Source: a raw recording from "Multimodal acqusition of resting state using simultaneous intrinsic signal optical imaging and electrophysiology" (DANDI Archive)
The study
The sensorimotor cortex of two anesthetized squirrel monkeys was recorded at rest over 35 sessions, with imaging and a 32-channel linear electrode array running together. The collection was made so that spontaneous blood-related fluctuations can be compared with local neural activity.

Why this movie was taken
It is one of those sessions, not chosen for its content. Adult male monkey W (6 years), array inserted at a somatosensory site, no stimulus. Left panel: still reference photo of the surface vessels, contrast-stretched and repeated in every frame. Right panel: label-free reflectance change at 630 nm. Mid-gray is no change; darker usually means more deoxygenated hemoglobin, brighter less, a slow and indirect sign of neural activity. Single cells are not resolved. Harsh black-and-white speckle is likely glare, the electrode or noise. The clip is an excerpt (raw frames 172-491 of 1810, imaged at 2 Hz, two averaged per frame, about 1 s per frame), 0-159 s. The authors' processed dR/R, apparently filtered to slow fluctuations, has 0.7 px smoothing and fixed contrast of -0.047% to +0.047%. No motion correction was added. Scale not recorded; orientation may be rotated or mirrored. The electrical recording is not shown.

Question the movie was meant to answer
Does reflectance change across the cortical surface and vessels at rest, and if so where and when?

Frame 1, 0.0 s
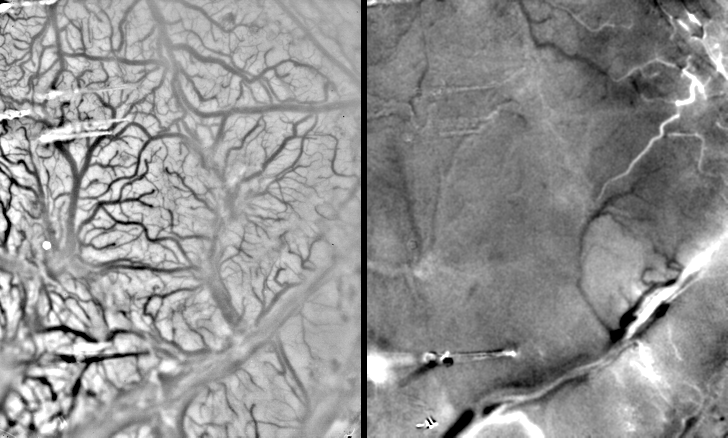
The system is the sensorimotor cortex of an anesthetized squirrel monkey, with its surface blood supply. Pial arteries send branches down into the tissue, capillaries unload oxygen to neurons and glia, and venules return darker, deoxygenated blood to the large surface veins seen in the reference photo. Firing neurons use oxygen and, with astrocytes, signal arterioles to dilate, usually a second or more later. Arterioles also oscillate on their own, near 0.1 Hz in many preparations, and breathing and blood pressure add to this. With no stimulus, the recording asks which of these spontaneous fluctuations appear, and where.

At this moment the vessels depart from baseline far more than the tissue. Most parenchyma sits near no change, but the large oblique trunk, probably a draining vein, has a bright core flanked by dark margins. A bright core fits less deoxygenated hemoglobin or less blood in the lumen; the dark margins could reflect a change in caliber or a slight shift of the brain, since motion was not corrected. A thin tortuous branch upstream or beside it is bright while the curved vessel near its end is dark, so vessels differ in phase. The tissue enclosed by that curved vessel is mildly brighter than its neighbor, hinting at regional differences in blood volume or oxygenation.

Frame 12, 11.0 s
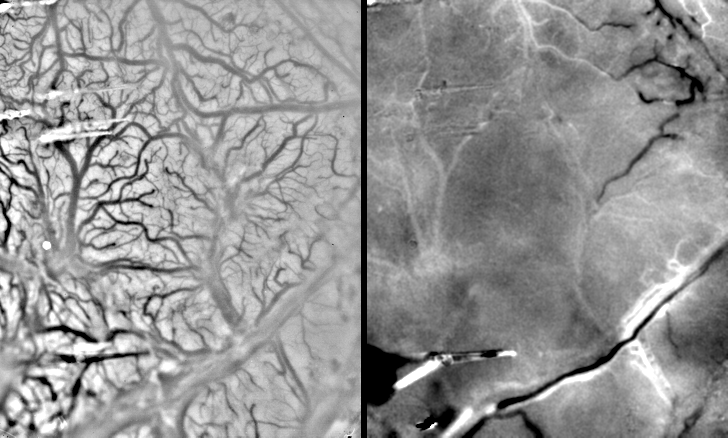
The supply and drainage vessels swing in opposite directions, as a spontaneous wave of arteriolar dilation would produce. The tortuous branch goes from bright to dark, fading to near baseline by about 6-8 s and darkening through 11 s. It is probably a pial artery that began narrowed and then widened, adding light-absorbing blood. Over the same seconds the curved vessel and its fine tributaries go from dark to bright, and the tissue they drain brightens by 9-11 s. The forked venous tree on the opposite side brightens too. Increased inflow would wash deoxyhemoglobin out of tissue and veins in this way.

The cortex is not uniform: parenchyma between the two drainage territories darkens from about 2 s, most at 4-7 s, then recovers, fitting a local rise in deoxyhemoglobin or blood volume, whose neural origin is untestable here.

The large trunk has not reversed as a whole: above the confluence its core is still bright but weakening, its far end has just faded to baseline, and the segment below the confluence is losing its darkness. Contrast around the electrode reverses at the same time, so a little tissue movement there is possible.

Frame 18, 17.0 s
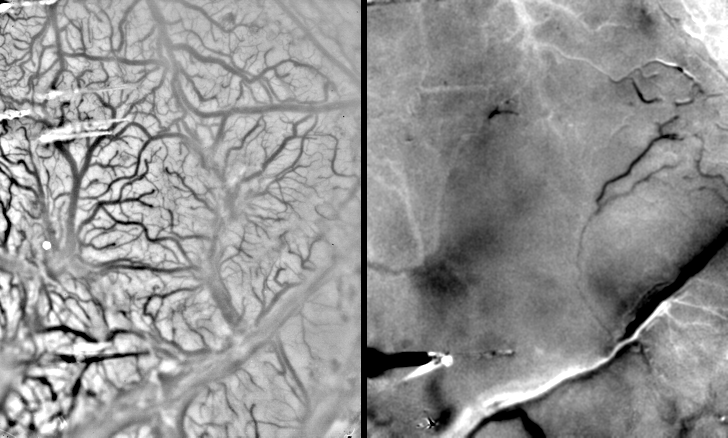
The washout of deoxyhemoglobin described earlier peaks and then reverses, in the tissue and its vessel almost together. The curved vessel is brightest around 13 s and the parenchyma it encloses around 14 s; the tissue fades from 15 s, and the fine tributaries and curved vessel turn dark at 16-17 s. The curved vessel changes sign along its whole length within about a second, so no front of darker blood can be followed along it toward the trunk, and neither drainage through a vein nor a change of caliber in an artery is excluded. Its dark-bright-dark swing takes roughly 17 s, slower than classic 0.1 Hz vasomotion, although filtering may shape it.

The tortuous loop loses its darkness and partly brightens, probably because the artery is narrowing again, while the segment beyond it stays dark.

Elsewhere a dark focus builds beside the left venous confluence from 13 s as the central parenchyma recovers, so the territories are not synchronized.

The trunk's paired dark and bright edges could be parallel streams, wall movement or a slight shift, but sharply contrasted small vessels elsewhere show no matching edges, so uniform brain motion is unlikely.

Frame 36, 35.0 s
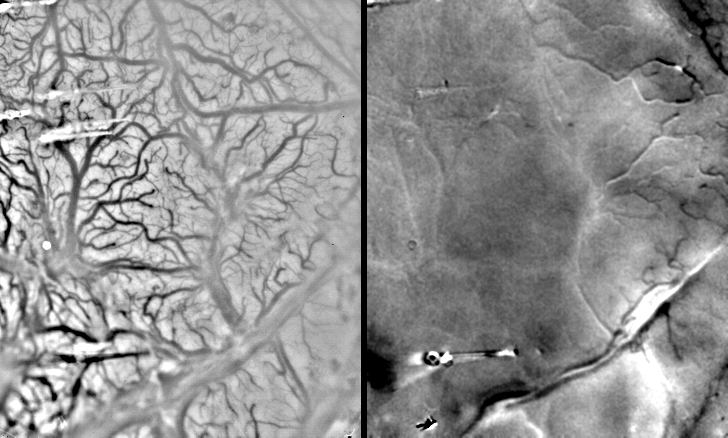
The territory enclosed by the curved vein goes through another cycle of deoxygenation and washout. Its parenchyma darkens deeply by 20 s, recovers through 23-29 s and is bright at 35 s. The tortuous loop and fine coiled vessels beside the trunk are bright at 20-23 s and largely dark by 32 s, opposite to the tissue. They are probably arterioles that narrow, letting deoxyhemoglobin accumulate, then dilate and flush it out.

The brightening starts in the outer drainage: fine tributaries brighten by 26 s. The junction and the whole curved vessel then turn bright together around 28-29 s and strengthen through 32 s. Tributaries leading the main vessel suits drainage through a vein, but the main vessel brightens along its length at once, so a front carried toward the trunk is not shown. The vessel was also already dark at 17 s, before this tissue's minimum near 20-22 s; as a vein it would have to drain tissue farther upstream too.

The central cortex is brighter at 23-26 s but darker by 32-35 s, so territories remain out of phase. The trunk's reversal at 35 s may include displacement.

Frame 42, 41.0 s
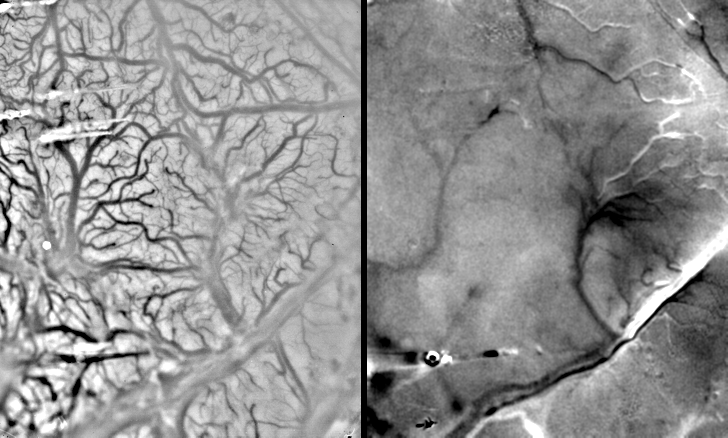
The territory of the curved vein swings back toward deoxygenation as its arterial supply probably constricts. Its fan of fine tributaries and nearby tissue darken from 36-37 s. The dark signal extends along the whole curved vein by 38-39 s and deepens through 41 s, as expected if deoxyhemoglobin-rich blood is draining toward the trunk. The tortuous loop loses its darkness and brightens with neighboring branches at 39-41 s, consistent with narrowing arteries holding less blood. Venous darkening begins before this brightening is obvious, so local constriction may not be the only cause; upstream flow or oxygen use could contribute.

The central cortex does the reverse, brightening from about 38 s, while the vein along its far side turns dark at 40-41 s. That vein may be carrying blood from the tissue's earlier deoxygenated phase, a delay between capillaries and drainage.

The trunk's upper segment stays bright despite receiving the darkened vein, so mixed inflow, caliber change or displacement must contribute there.

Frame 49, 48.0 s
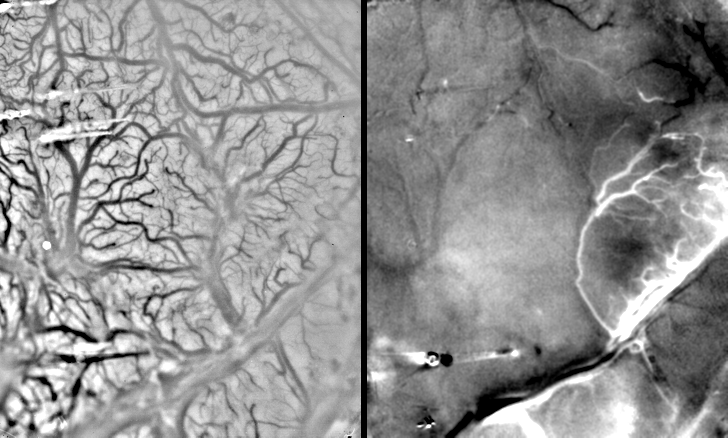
The curved vein's territory reaches its most deoxygenated state and starts to recover while its vessels take the opposite sign. Dark signal spreads from the tributary fan into parenchyma at 42-44 s, then shrinks to a residual core by 48 s, consistent with low flow easing. Meanwhile brightness moves from the outer branches to their junction by 44 s and along the curved vessel to the trunk by 46 s.

Those branches, which I called narrowing arteries, are continuous with this path, so they may instead be veins carrying oxygen-richer blood from farther upstream. The line is thinner and sharper than the earlier dark vein, however, so a narrowing artery beside it remains possible.

Behind it, the loop nearer the edge of the field flips dark from about 44 s, and the feeding segment darkens by 48 s, suggesting the next phase is arriving. Cortex beyond the lower trunk brightens as the far-side central vein loses its darkness, whereas tissue across the upper trunk is darker than baseline, so the territories remain unsynchronized.

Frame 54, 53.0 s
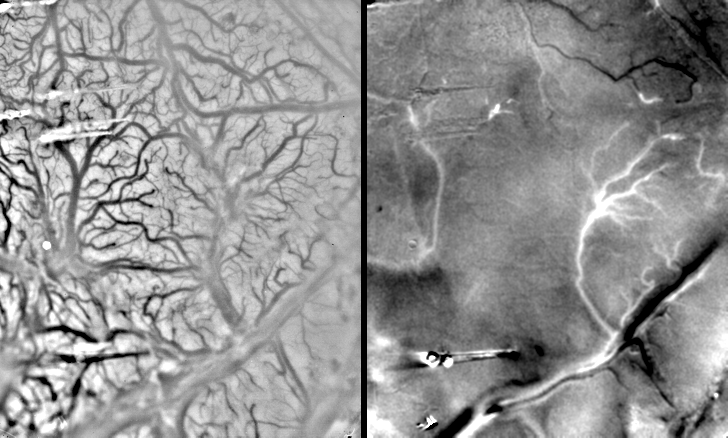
The curved vein's territory completes its washout: the residual dark core in its parenchyma fades by 52-53 s while the vein stays bright and its fine tributaries converge on a strong junction. Because the tissue no longer opposes the vessel, oxygen-richer blood in a vein fits better than the narrowing artery I kept open at 48 s, but the tissue has only returned to near baseline while the vessel is at its brightest.

The trunk upstream of their confluence does the opposite. Darkness appears from 51 s and fills that segment by 53 s, as the coiled branches beside it lose brightness, probably because they are dilating again. Below the confluence, a bright band continues from the curved vein, as expected if inflows of different oxygenation run side by side before mixing, although displacement could still add paired edges.

Other territories keep their own timing. The left forked veins turn bright from 50 s while tissue just beyond their confluence darkens, and darkness spreads from the outer end of a far winding vessel toward its parent vessel, probably deoxygenated blood draining inward.

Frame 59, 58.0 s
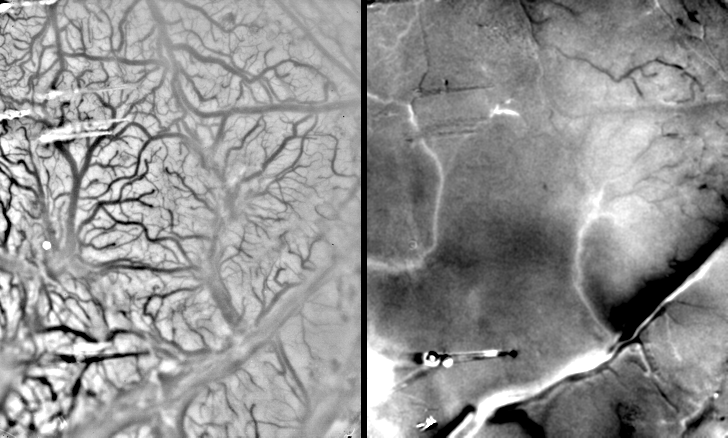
The curved vein's territory is now split: its upper parenchyma is washing out deoxyhemoglobin while tissue beside the trunk accumulates absorbing blood. The fine branches lose brightness from their outer ends toward the junction at 54-57 s, and several are dark by 58 s, just as the tissue between them brightens. Drainage of darker blood from farther upstream could produce that inward order. But opposite vessel and tissue signs also fit dilating arterioles, so I called the branches venous too firmly at 53 s; arteries may run beside the veins.

Next to the upper trunk, darkness engulfs the coiled branches by 55 s and spreads into parenchyma with a ragged front. That spread suggests rising blood volume or deoxyhemoglobin, perhaps following dilation of those branches, rather than displacement of the trunk's edge alone. The trunk below the confluence brightens and looks broader, although displacement could contribute there.

Central cortex darkens from about 56 s while the left forked veins stay bright, so the territories remain out of phase.

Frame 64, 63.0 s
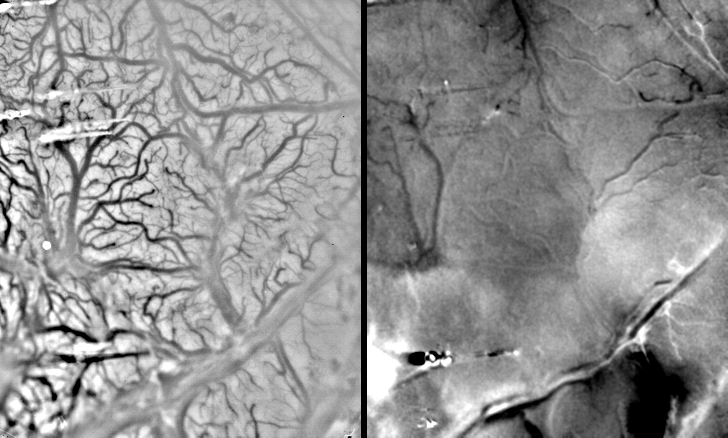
The dark territory beside the upper trunk is now clearing, most likely as blood volume or deoxyhemoglobin falls. Its ragged front retreats from 60 s and by 63 s only a residue remains near the confluence, while the trunk's far end brightens. Across the trunk the opposite begins: parenchyma darkens deeply from 60 s as neighboring fine branches turn bright. Opposite signs fit arterioles narrowing while poorly supplied tissue accumulates deoxyhemoglobin, though arterial identity is unproven.

In the curved vein's territory, darkness reaches the branch junction by 62-63 s as the vein loses its brightness. This inward order favors drainage of darker blood, but dilating arterioles remain possible because the tissue stays bright.

The left forked veins fade by 60-61 s and then darken, with their confluence leading the limbs, so simple upstream-to-downstream transport does not explain them. Tissue beyond it brightens simultaneously. Another vascular tree darkens from the field's edge inward. The lower trunk's bright band shrinks to paired edges as electrode contrast changes, so displacement may contribute there.

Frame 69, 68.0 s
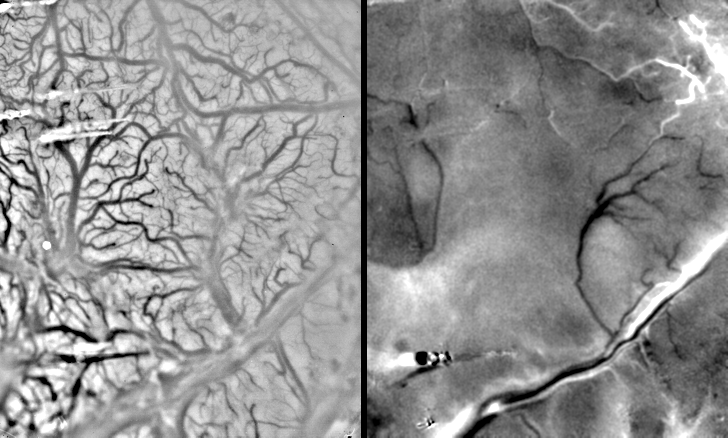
The curved vein's territory re-enters its dark phase, nearly repeating its state at 41 s. Dark signal strengthens from the branch junction and along the vein to the trunk by 65-66 s, then deepens as the finer tributaries join by 67-68 s. The tissue among them fades to mid-level, but the enclosed parenchyma stays bright, so the vein probably carries deoxyhemoglobin drained from farther upstream. Its dark troughs fall near 21, 41 and now 68 s, so successive swings last about 20 and 27 s here: longer than my early 17 s estimate and not evenly spaced, and filtering may shape them.

Meanwhile brightness advances from vessels at the field's edge through the tortuous loop by 66-67 s and toward the dark branches by 68 s. A travelling arterial constriction or an inflow of oxygen-richer blood could do this.

Across the trunk, the deep dark tissue clears by 67-68 s as neighboring fine branches turn from bright to faintly dark, fitting arterioles that dilate and flush it. The upper trunk brightens broadly, with possible displacement at its edges. The left forked veins remain dark, still out of step.

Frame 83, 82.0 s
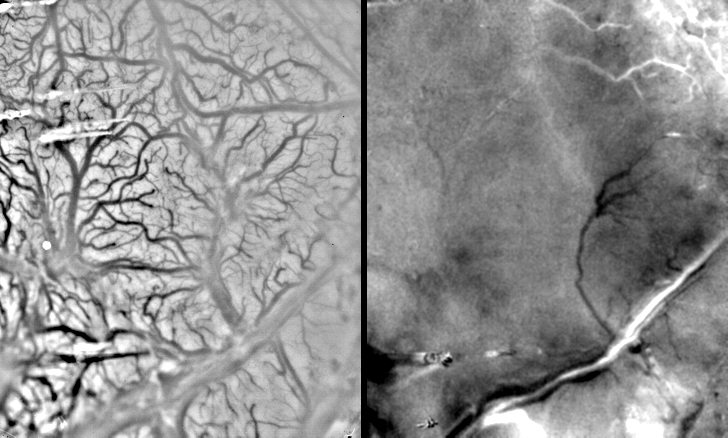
The curved vein's territory stalls in mid-cycle. Darkness peaks in the vein near 70 s and spreads into the enclosed parenchyma by 73 s, as tissue deoxyhemoglobin or blood volume probably rises. The vein then fades almost to baseline by 77 s while tissue beside the trunk brightens, but vein and tissue darken again by 82 s without a full bright phase. The washout was probably too weak or brief, so the swing I described at 68 s is not a stable period.

Brightness in the tortuous loop never passes into the tributaries: their outer ends turn dark by 73-75 s, and the loop fades before the field's edge brightens again at 80-82 s.

Across the trunk, a side vein turns from dark to bright at 69 s, peaks at 72-74 s and is still bright at 77 s, and a bright band then continues from its mouth down the trunk, consistent with oxygen-richer inflow. Electrode contrast changes too, so displacement may contribute.

The left forked veins lose their darkness by 73 s, whereas a dark patch emerges in nearby central cortex by 75 s and persists.

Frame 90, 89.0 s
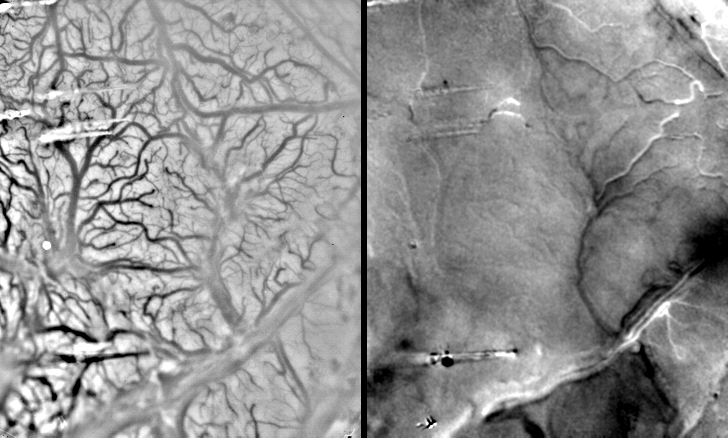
The curved vein's territory completes the deoxygenation that stalled earlier, then begins washing out. The vein and its tributary junction are darkest at 84-86 s, the enclosed parenchyma clears from 86 s, and the vein fades by 89 s, so tissue leads drainage this time. The clearing is incomplete: a dark focus beside the upper trunk intensifies and spreads across it by 88-89 s, probably local deoxyhemoglobin or blood volume.

Brightness now passes beyond the tortuous loop, reaching the outer tributaries by 86-87 s and the junction by 89 s. It fits oxygen-richer venous inflow, but the bright line lies beside still-dark branches, so a narrowing artery alongside them remains possible.

Across the trunk, a side vein darkens outward from its mouth and nearby tissue turns dark, while a neighboring fan of fine branches brightens from 86 s. These adjacent territories have opposite phases. The central patch fades and the left forked veins brighten faintly. New paired edges appear around the electrode by 86 s, but sharply contrasted small vessels elsewhere show none, so a whole-brain shift is an unlikely source of the trunk's reversals; local wall movement remains possible.

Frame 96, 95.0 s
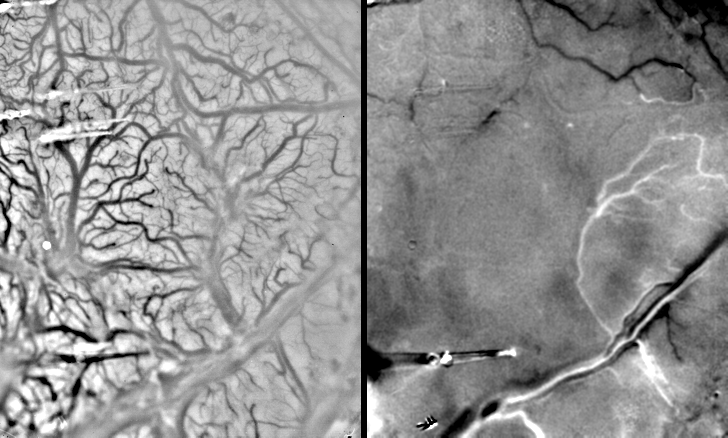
The curved vein's territory now completes the delayed washout, with oxygen-richer blood probably filling its drainage. Brightness reaches the tributary junction by 91 s, continues along the vein to the trunk by 92 s and strengthens through 95 s, with the finer tributaries joining. Because the dark branches themselves have now brightened, venous inflow fits better than the separate narrowing artery I kept open at 89 s. Behind this front, vessels at the field's edge and the tortuous loop turn dark from 92 s, so the next phase has begun upstream. The enclosed parenchyma develops dark patches from 93 s, showing that tissue does not simply follow its vein.

The dark focus beside the upper trunk retreats as its coiled branches brighten. Across the trunk, the fine fan reverses to dark by 93 s while the dark tissue nearby clears, fitting arteriolar dilation and washout. The side vein then brightens strongly, but from its mouth outward, so simple downstream transport is insufficient; displacement near the trunk may contribute.

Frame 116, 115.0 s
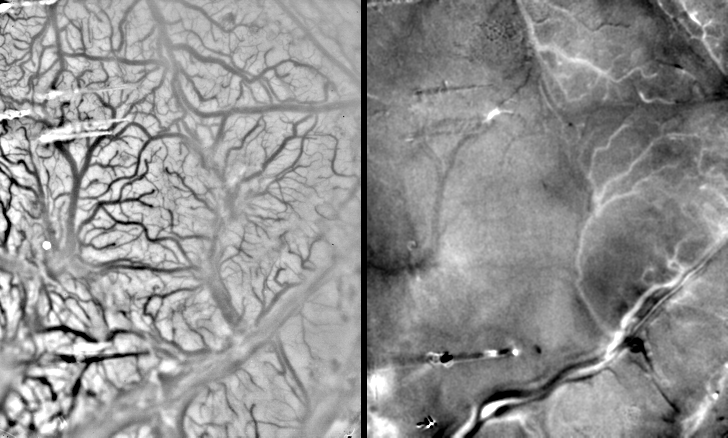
The curved vessel's territory and the central cortex trade phases, so blood supply or oxygen use is fluctuating separately on either side of this vessel. By 105-108 s the central parenchyma darkens deeply up to a sharp border near the vessel, while the enclosed tissue and upper trunk brighten, as deoxyhemoglobin washout would produce. By 112-114 s the pattern has flipped: the center clears and the enclosed tissue darkens, most strongly beside the trunk.

The curved vessel fades by 102 s and brightens again by 112 s without a full dark phase; only the tortuous loop and the outer tributary below it darken, at 103-108 s. The curved vessel and the coiled branches are now bright against dark tissue, as narrowing arterioles and accumulating deoxyhemoglobin would appear. A dark line also runs beside its lower course, so I favored venous inflow too strongly at 95 s; an artery and vein may run together in what the photo shows as one broad vessel.

A separate vascular tree is strongly dark until about 101 s, brightens strongly to 108 s, then dims, while the left confluence turns from bright to dark by 115 s. The trunk's edges also reverse; local wall movement could contribute, but other well-contrasted vessels show no sign of a brain-wide shift.

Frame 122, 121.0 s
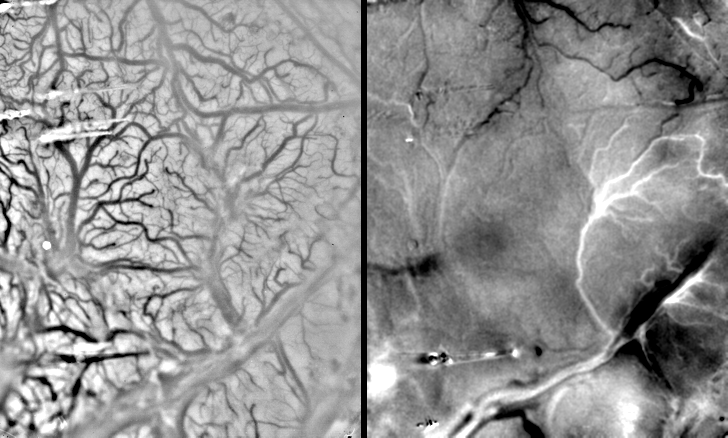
The curved vessel's territory is being flushed with oxygen-richer blood. Its dark parenchymal focus clears over 116-119 s while the vessel, junction and finer tributaries brighten together through 121 s. That agreement again favors venous washout over the narrowing arterioles I proposed at 115 s.

The upper trunk does the reverse: a dark strip widens from 116 s until it nearly fills the segment, and the coiled branches beside it lose their brightness. These branches are probably dilating arterioles, while the trunk may carry deoxygenated blood from farther upstream. Across it, parenchyma darkens deeply from 118 s as the fine fan brightens, repeating the opposition seen at 60-63 s and fitting reduced local supply. Displacement could still add to the trunk's edges.

The tortuous loop darkens steadily from 115 s and is deeply dark by 119 s, opposite to the curved vessel again. The separate vascular tree that it joins flips from bright to dark within about 3 s, after the loop has begun to darken, with its trunk at the field's edge among the first of its other parts to change; neighboring tissue brightens, consistent with dilating arteries. The left forked veins brighten although their confluence stays dark, and a new dark patch forms in central cortex.

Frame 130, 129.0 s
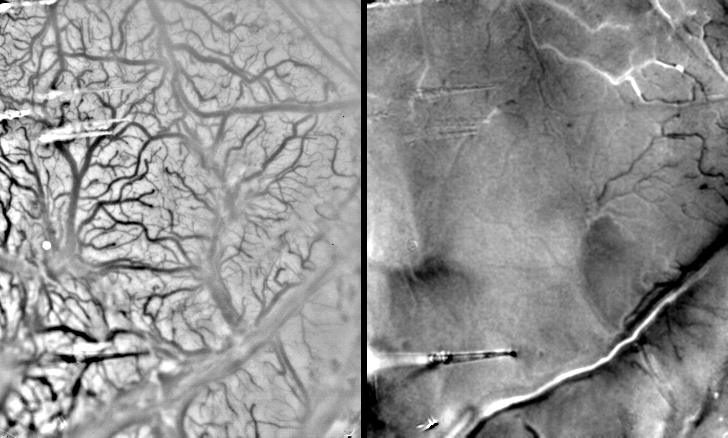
The curved vessel's territory passes from washout back toward deoxygenation, with tissue changing before its drainage. The enclosed parenchyma darkens from 124 s up to a sharp border at the still-bright vessel, which fades almost to baseline by 128-129 s. That lag fits a vein still carrying oxygen-richer blood while its tissue accumulates deoxyhemoglobin. Darkness also enters from the tortuous loop and outer tributaries by 126-128 s, before reaching the main vessel, so darker upstream blood, or dilating arterioles alongside, may be arriving.

Beside the upper trunk, darkness spreads into parenchyma by 124-125 s, then contracts to thin strands by 129 s. Across the trunk, the fine fan flips from bright to dark as its dark tissue clears, again fitting arteriolar dilation and washout. A bright line now runs along the whole trunk, but its paired dark edge and changing electrode contrast leave displacement possible.

The separate tree reverses to bright from its inner branch toward its outer loop, probably as arteries narrow, while the central patch clears.

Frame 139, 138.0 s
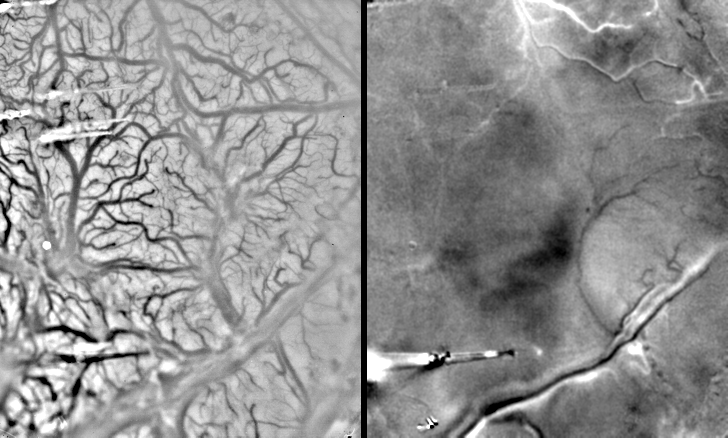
The curved vessel's territory is washing out deoxyhemoglobin while central cortex across the vessel accumulates it, nearly recreating the 105-108 s opposition. The enclosed parenchyma's darkness deepens and shifts away from the vessel by 132-134 s, then clears from the vessel and trunk sides, leaving the tissue bright by 138 s. The junction and vessel turn dark from 130-132 s and remain so, as a vein draining the earlier deoxygenated phase would; dilating arterioles, perhaps including the dark coiled branches beside the trunk, could also fit. Central parenchyma stays bright until about 134 s, then darkens steeply by 138 s, stopping short of the vessel.

The tortuous loop and an outer tributary brighten at 132-135 s, but the tributary turns dark before that brightness enters the main vessel, as at 73-75 s.

In the separate tree, a long branch darkens by 135-136 s, then brightens as brightness spreads from its trunk. Tissue between its branches darkens, probably because arteries narrow. The large trunk's bright line reverses; a whole-brain shift is an unlikely cause, since well-contrasted vessels elsewhere show no paired edges, but local wall movement remains possible.

